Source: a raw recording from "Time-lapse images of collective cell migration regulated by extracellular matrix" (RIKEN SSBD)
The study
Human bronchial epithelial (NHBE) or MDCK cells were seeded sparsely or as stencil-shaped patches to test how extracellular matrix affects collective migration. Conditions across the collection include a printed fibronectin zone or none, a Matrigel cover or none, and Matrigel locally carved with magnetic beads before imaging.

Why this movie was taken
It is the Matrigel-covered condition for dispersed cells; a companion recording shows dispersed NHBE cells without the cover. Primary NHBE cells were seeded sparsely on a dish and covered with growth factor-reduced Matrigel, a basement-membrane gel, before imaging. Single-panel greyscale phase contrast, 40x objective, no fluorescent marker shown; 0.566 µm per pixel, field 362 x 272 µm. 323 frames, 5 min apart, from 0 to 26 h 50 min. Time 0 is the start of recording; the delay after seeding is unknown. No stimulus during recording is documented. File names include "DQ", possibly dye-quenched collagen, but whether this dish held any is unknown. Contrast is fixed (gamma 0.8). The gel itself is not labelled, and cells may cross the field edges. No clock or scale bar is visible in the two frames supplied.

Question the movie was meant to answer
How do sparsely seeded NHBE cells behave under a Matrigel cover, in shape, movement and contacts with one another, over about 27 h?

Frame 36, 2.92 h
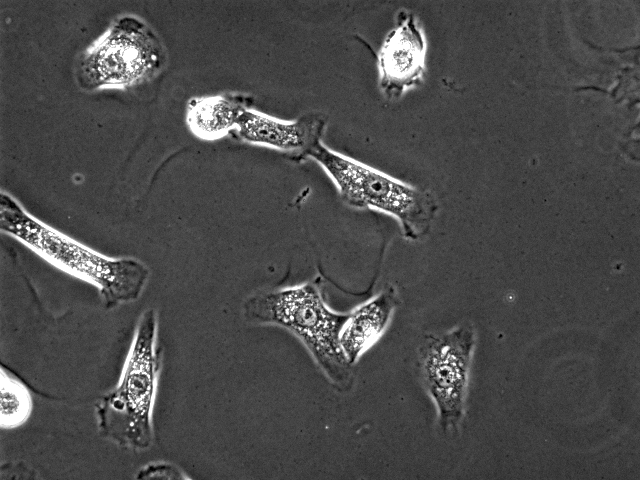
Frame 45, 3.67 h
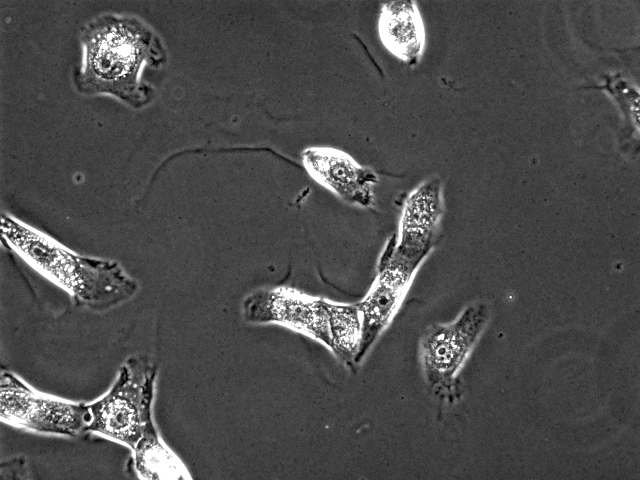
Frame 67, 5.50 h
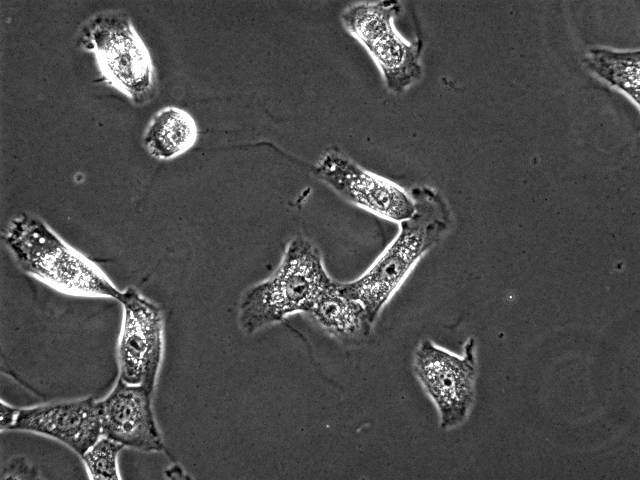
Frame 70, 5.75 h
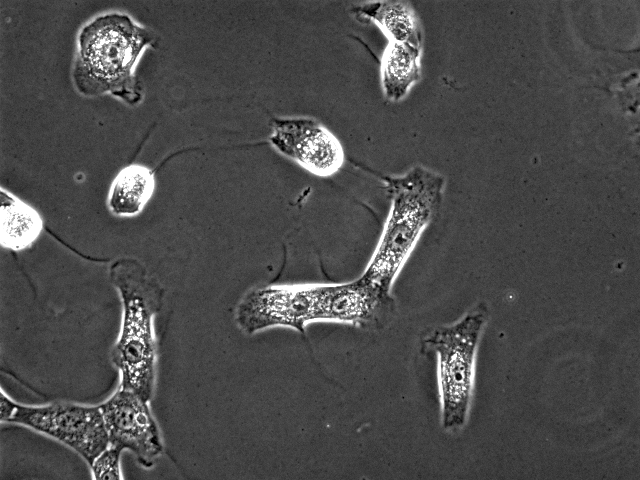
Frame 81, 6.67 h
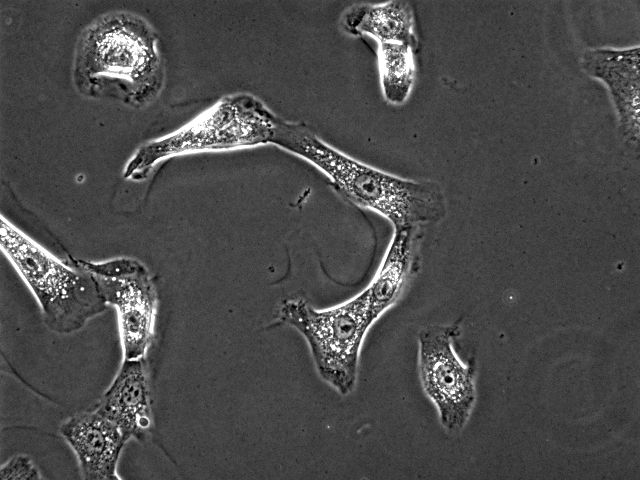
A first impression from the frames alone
The 20 h arch appears to follow a line already drawn by single cells in the first 3 to 4 hours. Seen: by 2.92 to 3.67 h the shuttling round cell has left a curved line running from the later left foot towards the crown. At 20.66 to 22.16 h the empty arch line has a similar course and, by eye, lies within roughly 10 µm of the early one. In between it carried single cells, a multicellular strand, a lone dividing cell and its daughters. The notes describe reuse but do not trace the final arch back to these first trails. Inference: the multicellular shape is largely inherited from early random movement that left a lasting defect or deposit, so the system is history-dependent. The early trail covers only part of the arch; the right limb was added later along another cell's path.

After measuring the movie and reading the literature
Cells under gel keep reusing early tracks
In one field of airway cells under Matrigel, a cell arch at about 20 hours lies close to a line already visible in the first four hours, because cells mostly keep to ground visited before, as the source paper reports in general terms.

First, the limits. This is one arch in one covered field; no second covered field is available, the gel is not labelled, and no bead test was possible. Of 14 early lines in the field that could be checked late, only 4 recur within 5 µm, against 1.8 by chance. Lasting lines are therefore not shown to be a general rule here.

For the arch itself the reader was largely right. After removing stage jitter with five debris specks, I traced the frame-252 curve and followed it whenever cells did not hide it. Right of the crown it is seen in four spells, frames 31-76, 103-118, 151-159 and from 223, within about 1 to 3 µm. Both limbs lie 5 to 8 µm further out early and on the late course afterwards; the left limb is hidden for about 12 h, so there the line could have moved or been remade. Early lines lie a median 4.0 µm from the late curve, against 13.8 µm for rotated or mirrored copies; lines from the first hour alone match less well.

Two details change. Parts of both limbs are present at frames 2-4, including an early right-limb curve. And the line is an inner edge rather than a centre line: cells mostly lie outside it, often crossing by a few micrometres, by over 6 µm in 33 frames and over 10 µm in 3 of 323.

Is the shape inherited? After 10 h, 89% of cell area lies on ground visited before 4 h (64% in the control). At 6-12 µm from a cell, visited ground was entered 16-44 times more readily than unvisited, but much of that is stepping back onto just-vacated ground. Leaving out the past 2 h, the ratio is about 6, in 21 of 21 windows, against 1.8 in 16 of 21 without the cover. The control cells also cluster differently, so the cover is not the only difference.

Seen, then: reuse of old ground and a persistent-looking arch line. Inferred: that the line is the wall of a carved gel pocket, and that early movement caused the later shape. A fibronectin deposit probably contributes.

The source paper already reports, apparently from this movie, that cells leave tracks under Matrigel and others follow them, with a stained fibronectin-containing tunnel. Footprint memory is known in MDCK cells. What remains is measurement on one arch, not a new phenomenon.

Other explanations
1. Fibronectin footprint on the dish as sole cause: about 12%; likely a contributor. For: fibronectin in tracks in the paper, MDCK footprint memory without gel. Against: the line is 5-8 µm displaced at both limbs relative to debris, though a remade line would give the same; the control shows some re-entry bias too, but weaker.
2. Line erased and remade at the inner edge of whichever cells are there: about 30% for both limbs, not excluded; less likely right of the crown, seen in four separate spells within about 1-3 µm. For: 10 of 14 early lines did not recur at the 5 µm test.
3. Retraction fibre or live process: under 5%; free-ended over many frames and present after cells pass.
4. Slow or tethered cells that stay put: about 10% contributor. Against: cells shuttle along the arch, and the bias remains when ground used in the past 2 h is left out.
5. Imaging artefact: no projection or averaging in the raw frames (single-plane phase contrast, every frame kept). Drift cannot make the match (1 µm residual). Phase halo or focus could shift an apparent line by a micrometre or so and hide faint lines; early/late maps pool frames (3 to 8 hits required), which favours persistent lines.

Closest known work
PMC8239002 (opened), nearest: same cells, cover and apparently this movie; reports tracks, path reuse, limited area and tunnel. Left as new: following one line from the first hours to a later arch, its 5-8 µm inward offset at the limbs, and measured re-entry, all in one field.
PMC8257581 (opened): single MDCK cells leave long-lived fibronectin/laminin footprints and turn back at the footprint edge. Same history-dependence; no gel cover or tunnel.
PMC6834294 (abstract only): contractile cells tear Matrigel into a network; endothelial-type assay.
PMC9110550 (abstract only): cancer cells in collagen channels that are supplied, not made by the cells.

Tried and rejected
- Loose early-line map: debris raised the null to 70% within 10 µm; replaced.
- Automatic line length in cell-free ground: about 180 (covered) against 220 µm (control), the wrong direction, because ragged lamella edges are picked up in the control; absence of tracks there is by eye only.
- Revisit fraction without distance matching: biased; replaced by checks, the latter cutting the ratio to about 6.
- First incursion count (60 frames deeper than 10 µm) included the debris speck; without it 3 frames.
- A first recurrence table (nearly all lines "within 10 µm") had no null and a lenient late map; the strict version gave 4 of 14.
- Arc bins 0 and 24 are artefacts: line end and debris speck.
- "Right limb only late": rejected.

